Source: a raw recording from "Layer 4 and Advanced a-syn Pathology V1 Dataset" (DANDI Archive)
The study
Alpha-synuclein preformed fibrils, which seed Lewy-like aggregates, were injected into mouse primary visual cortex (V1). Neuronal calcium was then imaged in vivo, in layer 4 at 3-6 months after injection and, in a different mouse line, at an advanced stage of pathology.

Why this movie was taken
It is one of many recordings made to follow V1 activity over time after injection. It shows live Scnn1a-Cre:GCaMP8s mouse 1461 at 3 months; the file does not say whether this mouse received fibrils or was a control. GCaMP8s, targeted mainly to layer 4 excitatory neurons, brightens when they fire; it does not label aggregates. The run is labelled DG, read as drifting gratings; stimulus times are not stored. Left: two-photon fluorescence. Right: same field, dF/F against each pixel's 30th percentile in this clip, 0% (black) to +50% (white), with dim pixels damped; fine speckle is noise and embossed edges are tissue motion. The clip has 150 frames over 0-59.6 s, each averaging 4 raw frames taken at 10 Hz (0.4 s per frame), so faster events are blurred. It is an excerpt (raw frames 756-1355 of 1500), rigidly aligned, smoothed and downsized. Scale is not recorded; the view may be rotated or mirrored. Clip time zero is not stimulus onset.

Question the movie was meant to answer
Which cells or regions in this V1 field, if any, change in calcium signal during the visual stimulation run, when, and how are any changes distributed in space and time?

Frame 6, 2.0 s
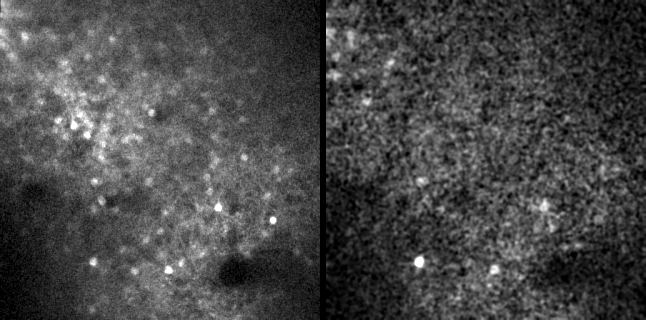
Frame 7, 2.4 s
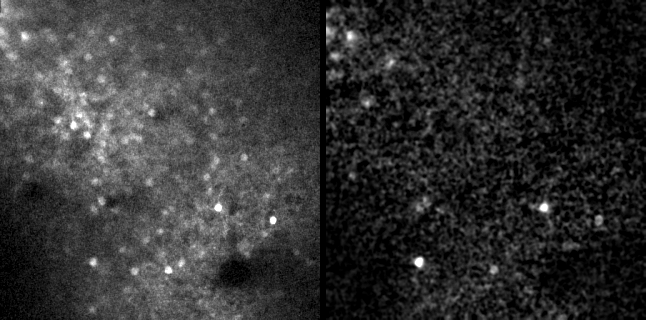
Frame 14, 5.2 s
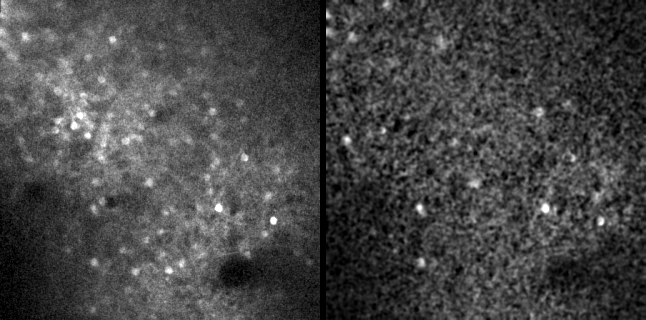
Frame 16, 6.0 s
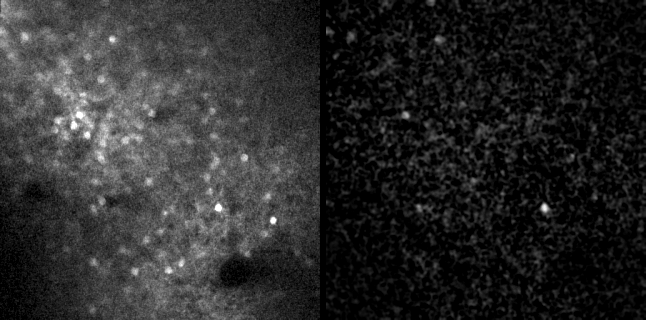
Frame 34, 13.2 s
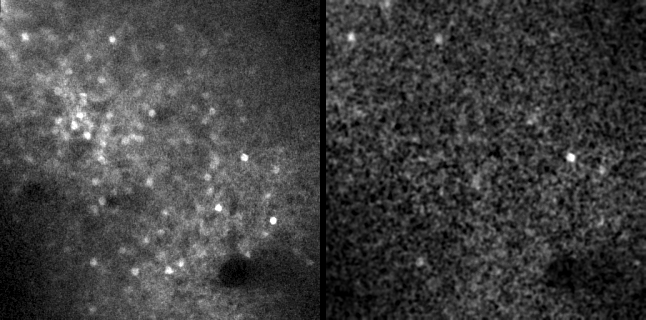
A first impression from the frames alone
The far-side neuron resumes on the original beat after missing about three cycles. Its bouts near 21.4 and 37.5 s are about 16 s apart, or four 4-s cycles, so the beat keeps its phase through the silence from about 25 to 35 s. A cell-intrinsic oscillator that stopped would not be expected to restart on the beat, so this favours an external clock such as the grating cycle. The gap itself is unexplained. Its strongest bouts, at 13.6 and 45.6 s, are about 32 s or eight cycles apart, which would suit a repeating eight-condition set. A fixed set of eight does not explain why the cycle near 25.4 s is silent while the one near 57.4 s is active. Random stimulus order, a change of state, or a shift of the cell out of focus remain possible.

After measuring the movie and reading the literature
One visual neuron skips beats, then rejoins on time
One visual-cortex neuron that brightened about every 4 seconds faded for about three beats and came back on time, while 33 of 43 independently selected cells kept that beat, so it was probably following a shared outside rhythm, but why it faded is unknown.

The causes cannot be tested directly here: stimulus times, running and pupil are not stored. The pause is one episode in one neuron.

The neuron does what the first reader described. It brightens on 12 of 15 cycles, with a 4.01-s period and 0.07 s scatter, and the first bout after the pause comes 0.11 s from its predicted time. The first missed cycle keeps a plateau; the next two show almost no on-beat response.

An outside beat is well supported, but not by phase return alone, which would occur by chance about 6% of the time. The better evidence is the field. Here 58 of 220 sites carry the 4-s rhythm, as do 45-67 of 220 in each of four other grating movies from three mice, and 0 of 220 in one spontaneous movie. Choosing cells only from frames outside 24-36 s, 33 of 43 kept phase during the pause, comparable with other blocks. Ten did not. This replaces my earlier 57-cell figures, which selection had inflated. That the clock is the grating remains an inference.

The dimming is unusual: 0.60 of normal at 26-34 s, lowest of 100 cells; 3 of 103 cells ever dim to 0.70 of their median for 8 s. The loss of response is less distinctive. In the same block, 16 of 43 paced cells had an equal or weaker normalised response, and some other cells fade in parallel.

Movement is possible but weakly supported. The pause overlaps the largest jitter, yet outside it jitter does not predict dimming, r 0.04, and 18 of 103 cells are at least as negatively coupled. Focus may contribute at 28-30 s, but the cell was already dim when image similarity matched later active periods. Weak stimuli in succession remain plausible.

A strong eight-condition repeat is disfavoured; implanted repeats of 0.5 s.d. would have been seen. The measured lag-8 value changes sign with cycle alignment and once exceeded its null, so a weak repeat stays open.

Could processing make this? The ratio display was not used for the measurements. Averaging and alignment were the same kind in the spontaneous movie, which lacks the beat; light leak was not separately tested. Rigid alignment cannot correct axial movement, so part of the dimming could be optical. The clip holds 60 of 150 s, so recurrence is untested. The nearest opened paper, PMC7092962, shows grating-driven layer 4 responses; only this single pause is new, and nothing links it to fibrils.

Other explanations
1. Private oscillator (<5%). For: one regular cell; 10 of 43 other paced cells were off phase in the pause. Against: 33 of 43 on phase. Phase return alone is weak, about 6% by chance.
2. Movement or arousal (about 25%). For: jitter 0.36-0.56 px/frame at 24-36 s against 0.11-0.21 before; jitter and target brightness correlate at r -0.43, one-sided shift p 0.023. Against: outside the pause r is 0.04, the 24 highest-jitter frames are as bright as the rest (80.9 vs 78.2), and 18 of 103 bright cells (the count may include the target) correlate at least as negatively. The association rests on one episode.
3. Focus or deformation (about 15% as main cause). For: masked local image correlation falls from 0.949 to 0.900 at 28.2-30 s, the same episode as the pause. Against: already dim at 26-28 s at 0.932, similar to 42-56 s with strong bouts; poor-correlation frames outside are normal (82.8 vs 82.3), only 8 frames; median cell falls 6%.
4. Weak or suppressive stimuli in succession (about 35%). For: layer 4 is tuned. Against: 12 of 12 other cycles give bouts, requiring broad tuning.
5. Fixed eight-condition order (about 10%). Against: active cycles at 1.6 and 57.6 s lie eight from pause cycles. For: with another cycle alignment lag-8 similarity is +0.025, above a shift null of -0.081 to -0.003, though it was -0.038 before. Implants of 0.25, 0.5 and 1 s.d. gave 0.063, 0.164 and 0.408: a strong repeat is disfavoured, a weak one is not excluded.
6. Stimulus light leaking into the detector. Whole-field 4-s power exists; ring subtraction removes additive light and cell phases differ, but leak was not tested separately.
7. Fibril pathology: not assessable.

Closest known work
Nearest: PMC7092962 (opened in part): about 90% of mouse layer 4 neurons respond to drifting gratings. Same: stimulus-driven layer 4 calcium responses. Differs: 6.5-s gratings with 13-s blanks; passages read do not discuss multi-trial pauses. Left as new: only one cell's pause of about three cycles with dimming.
PMC5289925 (opened in part): V1 neurons have stable individual locomotion correlations, -0.30 to 0.81. Same: cell-specific negative coupling exists. Differs: running measured.
PMC5030095 (opened in part): locomotion modulation in layer 4 resembles layer 2/3; 10% of layer 2/3 excitatory neurons inhibited in darkness. Differs: running measured; that fraction is not for gratings.
PMC7318612 (opened in part): axial motion alters brightness, chiefly of boutons. Same: artefact concern. Differs: synapses.
PMC8643497 (opened by keyword): matches were references only.
PMC11839951 (abstract only): brain state contributes to response variability.

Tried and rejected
Lateral shift as the cause of dimming: rejected by local-maximum tracking. Consecutive duplicate frames: none. Whole-field loss of response: rejected, 33 of 43 on phase. Response loss unique to the target: not supported (16 of 43 and 31 of 52 at or below it). Movement as a general predictor: not supported outside the pause. Strong eight-cycle repeat: disfavoured with an implanted control, weak repeat open. Cells with similar slow changes exist, for example r 0.76 at (y 93, x 137) and 0.61 at (y 135, x 87), so the slow fade may not be private. Pause prevalence: no noise control, not relied on. Matching the neuron across sessions: fields look different.

